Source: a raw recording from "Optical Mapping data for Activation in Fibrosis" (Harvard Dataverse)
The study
The authors optically map electrical activation in paced atria from 7 animals, 3 controls and 4 with a history of persistent atrial fibrillation (AF), each paced from four sites, to study activation in relation to atrial fibrosis.

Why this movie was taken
It is one recording of that collection. It shows the epicardium of the left atrial roof of an isolated, perfused goat heart, animal G19012, after at least 6 months of induced persistent AF; any arrhythmia was shocked away before pacing. Dye: di-4-ANEPPS (voltage); blebbistatin suppresses contraction. Pacing is from the "top" electrode (aortic side; may not be the top of the screen): regular S1 beats every 500-600 ms, then one premature S2. The excerpt is cut to start just before the last S1 and include S2; stimulus instants and S2 coupling are unknown. Left: raw fluorescence. Right: same field, -dF/F against the first 40 ms, black -0.4% to white 4.3%, brighter = depolarised, Gaussian-smoothed. Field 17 x 17 mm, 85 µm per movie pixel. 500 frames, 2.00 ms each (4 camera frames averaged), 3.206-4.206 s of an 8 s recording. Contrast is fixed; dim areas are noisy; drift and motion are uncorrected.

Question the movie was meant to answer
When, where and in what pattern does depolarisation appear and spread across the field after a regular and a premature beat?

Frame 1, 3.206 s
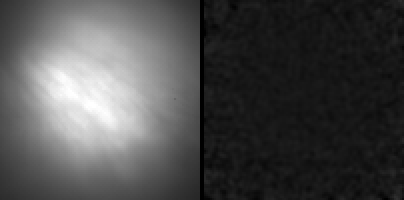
The left atrial roof is a thin sheet of muscle whose atrial myocytes are joined end to end by gap junctions and gathered into bundles. When pacing brings a myocyte to threshold, sodium channels open, its membrane depolarises within a few milliseconds, and current through connexins excites its neighbours; potassium currents later repolarise it. In atrial muscle generally, conduction is faster along fibres than across them. After at least six months of induced AF, this atrium has probably remodelled, with shorter action potentials and perhaps collagen separating the bundles, which could slow or bend a wave. Di-4-ANEPPS in the membranes reports voltage, while blebbistatin stops most contraction without stopping excitation. The experiment asks how this sheet carries a regular S1 and then a premature S2, which may reach muscle whose sodium channels have only partly recovered.

For now the myocytes appear to be at rest, in diastole before the last S1: the voltage map shows only faint mottling, with no depolarised patch or front, even in the close-up. Because the map is referenced to these first 40 ms, flatness alone does not prove rest. Oblique streaks in the raw fluorescence suggest surface bundles running diagonally, though brightness there also depends on illumination and dye loading, so it does not map fibrosis.

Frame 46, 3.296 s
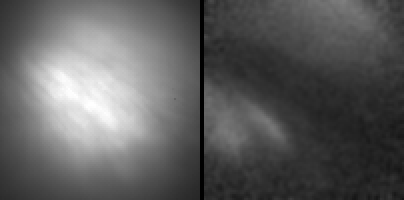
The atrial myocytes are now firing, almost certainly in response to the last S1. The map stays flat until about 3.278 s, well past its 40 ms reference, which strengthens the reading of diastolic rest. Faint depolarisation then appears by about 3.282 s in a broad, diffuse region at one edge of the sheet. From about 3.292 s a second area lights up on the opposite side, and by 3.296 s both are clear, separated by a strip still close to rest.

Excitation has therefore reached this epicardium in two places some 8-10 ms apart. The wave may have split around the strip, or travelled through deeper bundles and broken through to the surface; the field cannot show which. The second area has a sharp, elongated border parallel to the surface streaks, as expected if current passes more easily along bundles than across them, perhaps with fibrosis adding to the difference. The first region rises slowly and without a sharp front, so it could be partly deeper muscle, since the dye signal blends depth. Signals are still modest, so many cells are probably in early upstroke.

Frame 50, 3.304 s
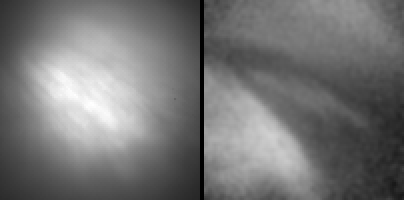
The S1 wave is now recruiting the left atrial roof quickly along its bundles and slowly across them. Over these 8 ms the sharply bordered area depolarises strongly and its half-depolarised tip advances about 6 mm roughly parallel to the surface streaks, an apparent speed of 0.7-0.9 m/s. Its long side, facing the strip, creeps forward by less than 1 mm. This fits end-to-end coupling, with fewer lateral junctions or collagen between bundles delaying sideways spread, although a wave arriving from depth could draw a similar border.

At 3.302 s the strip itself begins to fire: a faint streak appears within it, clear by 3.304 s, parallel to the bundles and separated from both active areas by less depolarised muscle. About 10 mm of it emerges within a few milliseconds, too fast for ordinary end-to-end conduction, so a deeper bundle has probably excited it from below along much of its length. The diffuse region brightens more gradually, as expected if the signal mixes layers firing at different times.

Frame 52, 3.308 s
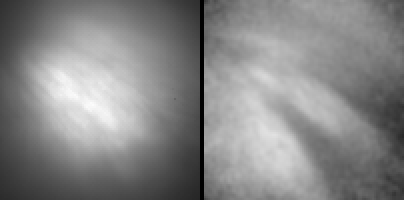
The middle bundle is now in its main upstroke, and the separate depolarised areas are joining into one activated sheet. Over these 4 ms its streak brightens along nearly its whole length and broadens to roughly 3 mm. The half nearest the joining end leads and the far end follows about 2 ms later, an apparent 3 m/s, two to three times faster than the wave inside the sharply bordered area. Deeper muscle probably excites it from below. In computer models, sparse lateral junctions alone can make a neighbouring strand fire almost simultaneously (PMC6131618), but the muscle between streak and border lags the streak, which makes sideways charging less likely.

The diffuse region, after its slow early rise, takes a second, steeper step together with the bundle, strongest in the muscle beside it. A deep layer probably fired first and the surface layer only now. Between streak and border a wedge of less depolarised myocytes closes like a zipper by about 4-6 mm while the border itself creeps only about half a millimetre; converging fronts make such a junction outrun either wave, so this is not a conduction speed. Muscle at the far edge beyond the streak also lags.

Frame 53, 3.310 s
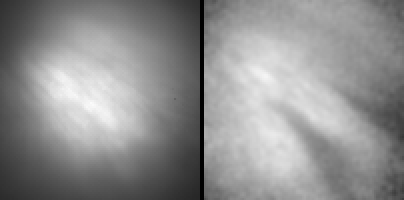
The middle bundle's myocytes are completing their upstroke and now approach the level of the sharply bordered area, while late muscle survives as two tapering wedges, one along each side of the bundle. Over these 2 ms the bundle brightens along its length and its brightest far end barely moves. Muscle beyond that end rises diffusely over several millimetres, which again fits excitation from deeper layers better than a tip running along the surface, although a very fast wave is not excluded.

The wedge facing the border loses about 2-3 mm at its apex, yet its sides shift only a few tenths of a millimetre and its interior rises as a whole. Weak lateral coupling probably lets the bundle fire before its flanks, with deeper current slowly recruiting those cells; blended depth signals and averaging also stretch the apparent upstroke. The second wedge, opening to the far edge, stays darkest, so its surface myocytes are probably among the last recruited. Fibrosis could cause such delays, but the voltage signal cannot show collagen.

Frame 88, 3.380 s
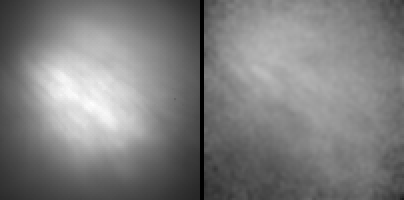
The left atrial roof has finished its S1 activation and is now repolarising, gradually and without a sharp front. By 3.322 s both late wedges have filled in, so every part of the sheet visibly fired, with no lasting block. The signal then falls steadily, as inward calcium current probably wanes and potassium currents take over. In other AF-remodelled atria, reduced L-type calcium current shortens this phase; one beat without a control cannot show that here.

Myocytes in the sharply bordered area recover first, clearly lower by 3.368 s and past half-repolarised about 77 ms after their upstroke. By 3.380 s the late-firing wedges have also fallen further than the middle bundle, and the diffuse region stays most depolarised. Recovery therefore does not follow firing order: the diffuse region was the first to depolarise, so action potential duration probably varies across the sheet. Tissue shift stays within a few micrometres, too little to produce differences this large. No area has clearly returned to rest.

A thin, dimmer band persists beside the bundle after activation, so part of the wedge's earlier darkness was probably weaker local signal, not only delay.

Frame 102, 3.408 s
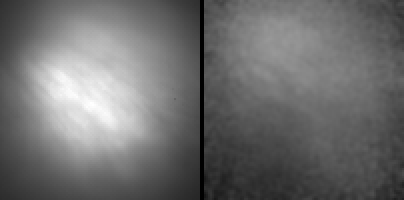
The left atrial roof is still repolarising, and recovery is spreading as a broad gradient, not a front. Over these 28 ms the signal falls steadily everywhere, probably as outward potassium currents exceed the fading calcium current. The sharply bordered area still leads, down to about a quarter of its peak some 110 ms after its upstroke. The muscle opposite, across the middle bundle and within the early-firing diffuse region, keeps about two thirds of its peak, so the recovery difference seen at 3.380 s is sustained.

The bundle's bright streak fades into its surroundings, and the diagonal boundary between earlier- and later-recovering muscle softens. Slow repolarisation gives gap-junction current time to even out neighbouring cells' voltages, which probably helps smooth this boundary, although falling signal and blended depth would also blur it.

Sodium channels usually recover as the membrane repolarises, so the early-recovering muscle would probably be excitable first if S2 came soon. No area is clearly back at rest.

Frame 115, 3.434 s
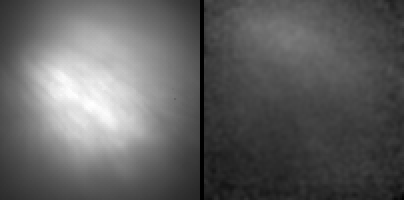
The left atrial roof is now late in repolarisation after S1, and the last clearly depolarised muscle is shrinking to a patch beyond the middle bundle, opposite the sharply bordered area. Over these 26 ms the voltage signal falls almost everywhere. The bundle's streak disappears, and the sharply bordered area approaches its diastolic level. The remaining patch keeps a roughly diagonal flank toward the bundle and is only now near half of its peak, about 125 ms after the main upstroke.

This patch lies within the diffuse region that began to depolarise first, so it recovers last because its action potentials last longer, not because it fired late. Its retreating edge is probably not a wave: each myocyte repolarises on its own schedule, softened by coupling to its neighbours. Inward-rectifier current probably now helps pull cells back toward rest; in other AF-remodelled atria it is often increased. Tissue shift is far too small to produce this contrast, which favours a real recovery difference. No new upstroke appears, so S2 has not visibly captured this field.

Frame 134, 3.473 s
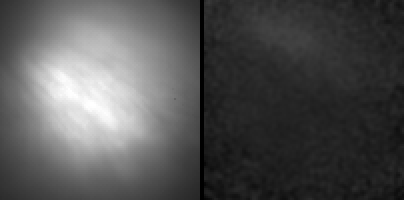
The left atrial roof is finishing its recovery from S1, and most of its myocytes are now near resting voltage. Over these 39 ms the middle bundle catches up with the sharply bordered area, so the gradient between them almost disappears. The voltage signal falls more slowly toward the end, as expected when cells approach the potassium equilibrium potential and little driving force remains for inward-rectifier current.

The late-recovering muscle beyond the bundle shrinks to a faint band, roughly parallel to the surface streaks, still just above its surroundings about 165 ms after the main upstroke. Coupling along bundles probably keeps cells within the band in step, while weaker lateral coupling preserves its flank. At this low signal, drift or residual motion could contribute.

Most sodium channels have probably regained availability, perhaps least completely in this band, where a premature wave might slow. No new upstroke appears, so S2 has not yet visibly reached the field.

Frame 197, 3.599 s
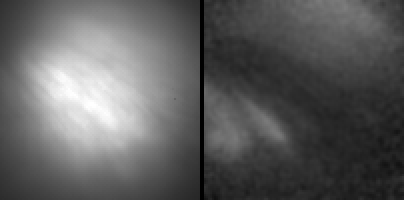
The left atrial roof has returned to rest and is now being excited again, almost certainly by the premature S2. The last repolarising band fades by about 3.515 s, and the sheet stays flat through 3.579 s. Depolarisation then rises in the diffuse edge region from about 3.585 s and, some 8-10 ms later, in the sharply bordered area on the opposite side, while the strip between them remains near rest.

This repeats the early S1 pattern and its order about 300 ms before, much sooner than a regular beat. The wave has probably used similar routes, set by bundle architecture and possibly deeper connections. Its modest signal suggests many myocytes are still in early upstroke. The sharply bordered area shows a narrow streak about 5 mm long, parallel to the surface bundles, beside a broader patch, as expected from weak lateral coupling or deeper activation.

Over 60 ms at apparent rest probably let most sodium channels recover. The quiet strip may only be late; slowing or block cannot yet be judged.

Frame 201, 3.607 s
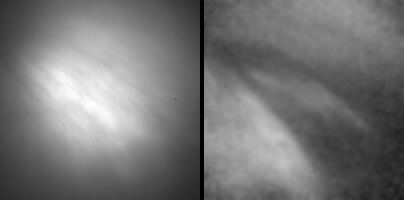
The premature S2 wave now activates the left atrial roof much as S1 did, running quickly along the bundles and slowly across them. In the sharply bordered area, the narrow streak and the broader patch beside it merge by 3.603 s as the myocytes between them depolarise. The half-depolarised tip advances about 6 mm in 8 ms, an apparent 0.7-0.9 m/s, while the long border creeps only about half a millimetre sideways.

The middle bundle follows, faint at 3.605 s and clear by 3.607 s, with about 10 mm rising almost together. This repeats the S1 pattern, so the same deeper inputs probably excite it, although a very fast surface wave is not excluded.

From both areas firing to the streak becoming clear takes about 8 ms, as in S1. Most sodium channels here had therefore probably recovered enough to avoid obvious slowing, within 2 ms sampling. Muscle flanking the bundle and at the far edge still lags, so block there cannot yet be judged.

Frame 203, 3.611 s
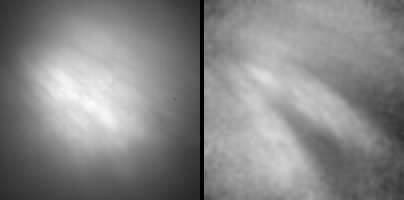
The middle bundle is now in its main S2 upstroke and, at one end, joins the diffuse region and the sharply bordered area into one depolarised sheet. Over these 4 ms its myocytes brighten along most of the bundle together. A short patch about 2-3 mm long near the joining end stands out, but its cells reach mid-upstroke at the same time as their neighbours, so it is stronger local signal and not a separate input. Timing is smooth along the bundle: the half toward the joining end leads and the far end follows about 2 ms later, as in S1. Deeper muscle probably excites a long stretch at once, although a very fast surface wave is not excluded.

The wedge facing the sharp border closes at its apex by roughly 4-6 mm, while the border itself barely moves. That matches S1, as does the 4 ms from clear streak to main upstroke, so the premature beat shows no obvious extra delay here. Both tapering wedges remain less depolarised, probably because lateral coupling is weak. The one facing the border is rising inside; muscle toward the far edge still lags, so local block there remains unsettled.

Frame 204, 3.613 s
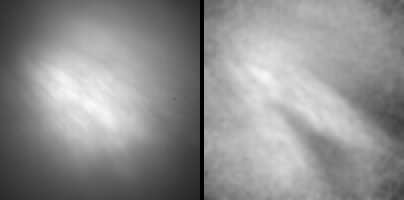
The middle bundle's myocytes are completing their S2 upstroke, while the muscle on both flanks is being recruited more slowly. Over these 2 ms the bundle rises along its length to about the level of the sharply bordered area, yet its sides shift by only a few tenths of a millimetre and its bright far end by perhaps half a millimetre. This again fits near-simultaneous excitation from below, although a very fast surface wave is not excluded.

The wedge facing the sharp border loses about 2-3 mm at its apex as its whole interior depolarises, probably through deeper current and weak lateral coupling. The opposite wedge also brightens where it lies nearest the diffuse region, leaving its darkest muscle at the far edge. Lasting block in either wedge therefore looks less likely, though that last corner is undecided. The S1 wave had reached a similar stage about 303 ms earlier, so S2 shows no obvious added slowing.

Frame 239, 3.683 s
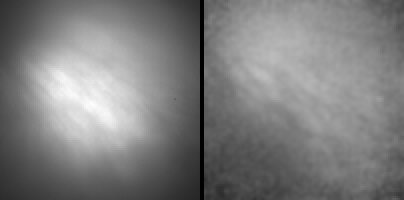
The left atrial roof has completed its S2 activation and is repolarising in the same spatial order as after S1. By 3.625 s both late wedges, including the far-edge muscle left undecided, have depolarised, so the premature wave leaves no visible lasting block here. The signal then falls gradually, probably as calcium current fades and potassium currents dominate.

Myocytes in the sharply bordered area again recover first: they are clearly lower by 3.659 s and much lower by 3.683 s, while the middle bundle, diffuse region and opposite muscle stay more depolarised. The diffuse region also fired early, so activation order alone cannot explain this. The repeat favours a stable regional difference in action potential duration, perhaps from potassium or calcium currents. Premature beats often shorten action potentials. Here the sharply bordered area half-repolarises about 73 ms after its upstroke, against about 77 ms after S1, from a peak roughly a tenth lower; the tissue shifts by nearly 10 micrometres during this beat, enough to contribute to changes this small.

The thin dim band beside the bundle returns after activation, supporting weaker local signal there.

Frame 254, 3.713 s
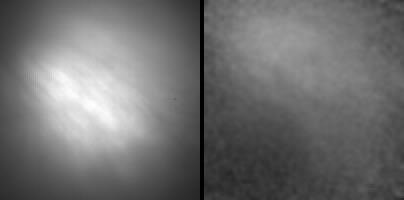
The left atrial roof is still repolarising from S2, and its recovery keeps the pattern seen after S1. Over these 30 ms the voltage signal falls almost everywhere, with the sharply bordered area lowest. The low-signal region widens gradually by a few millimetres across the bundles and toward the bundle's joining end. It spreads as a soft gradient, far more slowly than the upstroke did, so cells are probably recovering on their own schedules while gap-junction current smooths the differences between neighbours.

The short bright streak beside the thin dim band fades into its surroundings by the end. The muscle beyond the middle bundle, within the early-firing diffuse region, remains most depolarised.

The middle bundle half-repolarises about 100 ms after its upstroke, as it did after S1, so the premature beat leaves its action potential duration essentially unchanged; the slight shortening in the sharply bordered area is the exception. The regional recovery difference could favour re-entry after an earlier stimulus, but no new upstroke appears here.

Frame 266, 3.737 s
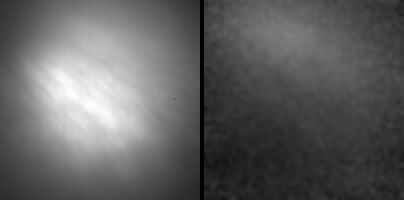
The left atrial roof is now in late repolarisation after S2, and its last clearly depolarised muscle is again the patch beyond the middle bundle, opposite the sharply bordered area and within the diffuse region that fired first. Over these 24 ms the voltage signal falls steadily nearly everywhere, and the sharply bordered area comes close to its diastolic level. The patch dims and narrows into a soft oblique band as its flank toward the bundle retreats by roughly 3-4 mm, probably because neighbouring myocytes reach rest in sequence while inward-rectifier current takes over.

About 125 ms after the main upstroke, S1 left a similar patch in the same place. This repeat strengthens the case for a stable regional difference in action potential duration, with membrane currents and coupling as possible causes; the tissue moves too little to create so large a contrast. Sodium channels are probably recovering last in this band. No new upstroke appears, so despite this uneven recovery S2 has not visibly started re-entry here.

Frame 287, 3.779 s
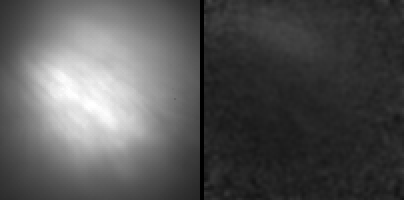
The left atrial roof is finishing its recovery from S2, with the middle bundle and the sharply bordered area now almost equally close to diastolic voltage. Over these 42 ms the last depolarised muscle, beyond the bundle, dims steadily to a faint oblique patch, still roughly along the surface streaks. Judged relative to its own fading peak, the patch stays about 12 mm long while narrowing from about 7 to 5 mm.

The late-recovering myocytes therefore fade nearly in step along the band while its flanks close in. This fits stronger coupling along bundles than across them, although a fixed stripe of longer action potentials would look the same. Inward-rectifier current is probably bringing these last cells to rest.

About 168 ms after the main upstroke, S1 left a similar remnant, so prematurity has not obviously changed late repolarisation here. No new upstroke follows, although much of the sheet is probably excitable again, so this recovery gradient has still not produced visible re-entry.

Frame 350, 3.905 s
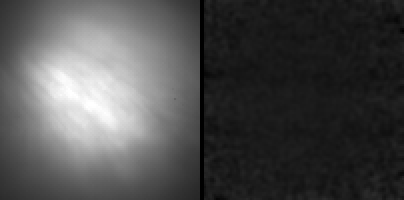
The left atrial roof has returned to diastolic rest after S2, and the premature beat has triggered no visible further beat. The last late-recovering myocytes, beyond the middle bundle, are barely above their surroundings at 3.799 s and indistinguishable from them by 3.821 s, about 210 ms after the main upstroke. S1's remnant faded at a similar delay, so prematurity has not obviously prolonged recovery.

The sheet then stays without any patch or front through 3.905 s. Inward-rectifier current probably holds the myocytes near the potassium equilibrium potential, and most sodium channels should be available again. Small, nearly uniform changes in signal over this period are probably baseline drift, not voltage.

The quiet period now extends about 295 ms beyond the S2 upstroke, roughly the interval at which S2 followed S1. Excitable muscle alone is therefore not enough: with no lasting block and no visible wave still circulating, nothing remained to re-excite this field, although activity elsewhere cannot be excluded.

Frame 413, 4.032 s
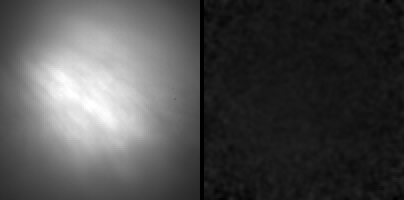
The left atrial roof stays at diastolic rest, with no patch or front through 4.032 s, about 420 ms after the main S2 upstroke. Each earlier action potential took roughly 200 ms to fade, so a full beat is unlikely to have gone unnoticed. The faint mottling changes from moment to moment without spreading, as expected from noise rather than small depolarisations.

Had S1 pacing continued on its original 500-600 ms count, another beat would have been due by about 3.9 s. Its absence fits a stimulus train that ended with S2, or one whose count restarts from S2 and is not yet due, and shows that this muscle does not fire unprompted here. Working atrial myocytes normally have little pacemaker activity, because inward-rectifier current holds them near rest. The sinus node should eventually drive the atrium, but no beat from it has reached this field, possibly because pacing has briefly suppressed it. Even after long-standing AF, one premature beat at this coupling has therefore not visibly restarted arrhythmia here.

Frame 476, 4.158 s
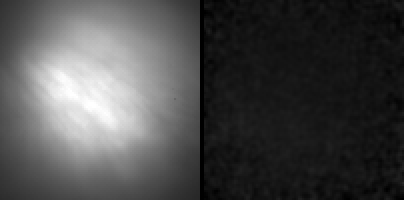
The left atrial roof is still at diastolic rest, with no patch or front through 4.158 s, about 545 ms after the main S2 upstroke. The faint mottling, strongest in the dim outer muscle, flickers without spreading, so it is probably noise.

In other AF-remodelled atria, leaky ryanodine receptors can release calcium in diastole, and sodium-calcium exchange then depolarises the membrane as a delayed afterdepolarisation (PMC11976400). No such event reached threshold and spread here. Small or isolated ones would be missed, because resting neighbours drain their current through gap junctions and the remaining signal could hide in the noise.

If the stimulator restarts its 500-600 ms count from S2, and the delay from electrode to field is unchanged, the first faint depolarisation of the next S1 is due between about 4.085 and 4.185 s. A restart much shorter than 570 ms now looks unlikely, but a longer one remains possible.

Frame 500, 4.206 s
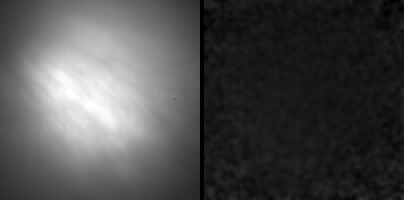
The left atrial roof remains at diastolic rest to the end of the excerpt, with no patch or front through 4.206 s, about 595 ms after the main S2 upstroke. The mottling still flickers without spreading. Even a 600 ms count restarted from S2 should have brought the first faint depolarisation by about 4.185 s and two clearly active areas by 4.20 s, if the delay from the electrode were unchanged. Pacing has therefore probably stopped.

Across the movie, the regular and premature waves appeared in the same two areas, ran fast along bundles, crept across them, and filled the middle bundle almost at once, probably from deeper muscle. S2 came about 300 ms after S1 without visible added slowing or lasting block, so most sodium channels had probably recovered. The repeated lateral delays suggest fixed architecture, perhaps including fibrosis, but this voltage map alone cannot show collagen's part.

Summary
Myocytes of the left atrial roof conduct excitation through gap junctions, probably more easily along their bundles than across them. After flat diastole, S1 depolarised the diffuse edge region faintly at 3.282 s and the sharply bordered area opposite from about 3.292 s, with a quiet strip between them. The sharp area's tip ran roughly along the surface streaks at an apparent 0.7-0.9 m/s while its long side crept. From 3.302 s the middle bundle rose along about 10 mm almost together, its flanks followed, and all visible muscle had fired by 3.322 s. Repolarisation, probably driven by potassium currents as calcium current waned, was gradual. The sharply bordered area led, and a patch within the early-firing diffuse region recovered last, fading by about 3.515 s. S2 repeated this sequence about 302 ms after S1: two areas by 3.599 s, the bundle from 3.605 s, the whole sheet by 3.625 s and rest by 3.821 s. No further beat appeared by 4.206 s.

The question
The movie answers clearly when and where depolarisation appears at this surface, but only partly how it gets there. Both beats appear in two separate areas (3.296, 3.599 s), extend along the bundles, then fill the middle bundle nearly at once (3.304-3.310, 3.607-3.613 s) and its flanks last. Most of the field reaches mid-upstroke within about 14 ms in both beats; local S1-to-S2 intervals differ by only 1-2 ms, with no visible lasting block. Two control atria paced from the same site crossed the field in about 5 and 9 ms, and another AF atrium needed about 32 ms and slowed further with S2, so these few animals differ widely. Unknown stimulus times prevent measuring delay from the electrode, so slowing outside the field could be missed. One surface view cannot separate deep breakthrough from very fast surface conduction, and apparent speeds may not be true conduction velocities.

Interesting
First, the middle bundle reaches mid-upstroke along about 11 mm within some 2 ms in both beats, and the muscle beside it in the diffuse region rises in two steps, the second with the bundle. Deeper muscle probably fires first and excites the surface layer from below (moderate confidence). Sparse lateral coupling can also make a strand fire nearly simultaneously in models (PMC6131618), although muscle between the bundle and the sharp border fires after the bundle. Simultaneous endocardial mapping or plunge electrodes could show whether depth fires first.

Second, recovery order repeats and does not follow activation: the diffuse region and the sharply bordered area both fire early, but half-repolarise after about 130 and 75 ms. In-plane tissue shift is far too small to explain this. It suggests a stable difference in action potential duration, wider than in the two controls examined, which could favour re-entry after an earlier S2 (moderate confidence; one animal). S2 shortens only the early-recovering muscle, by about 5 ms, close to what motion could mimic. Microelectrodes, ratiometric mapping and shorter couplings would test it.

Third, activation jumps by about 4-7 ms within 0.7 mm at the sharp border, and S2 adds at most about 1 ms. This suggests fixed architecture, such as fibre direction, weak lateral coupling or collagen, more than incomplete sodium-channel recovery (low to moderate confidence; one coupling, one pacing site). In goats, six months of AF produces fibrosis in the outer atrial wall that impairs transverse spread (PMC6131618, PMC7047215). Pacing from other sites would show whether the border depends on wave direction, and registered histology with collagen and connexin staining could separate the causes.

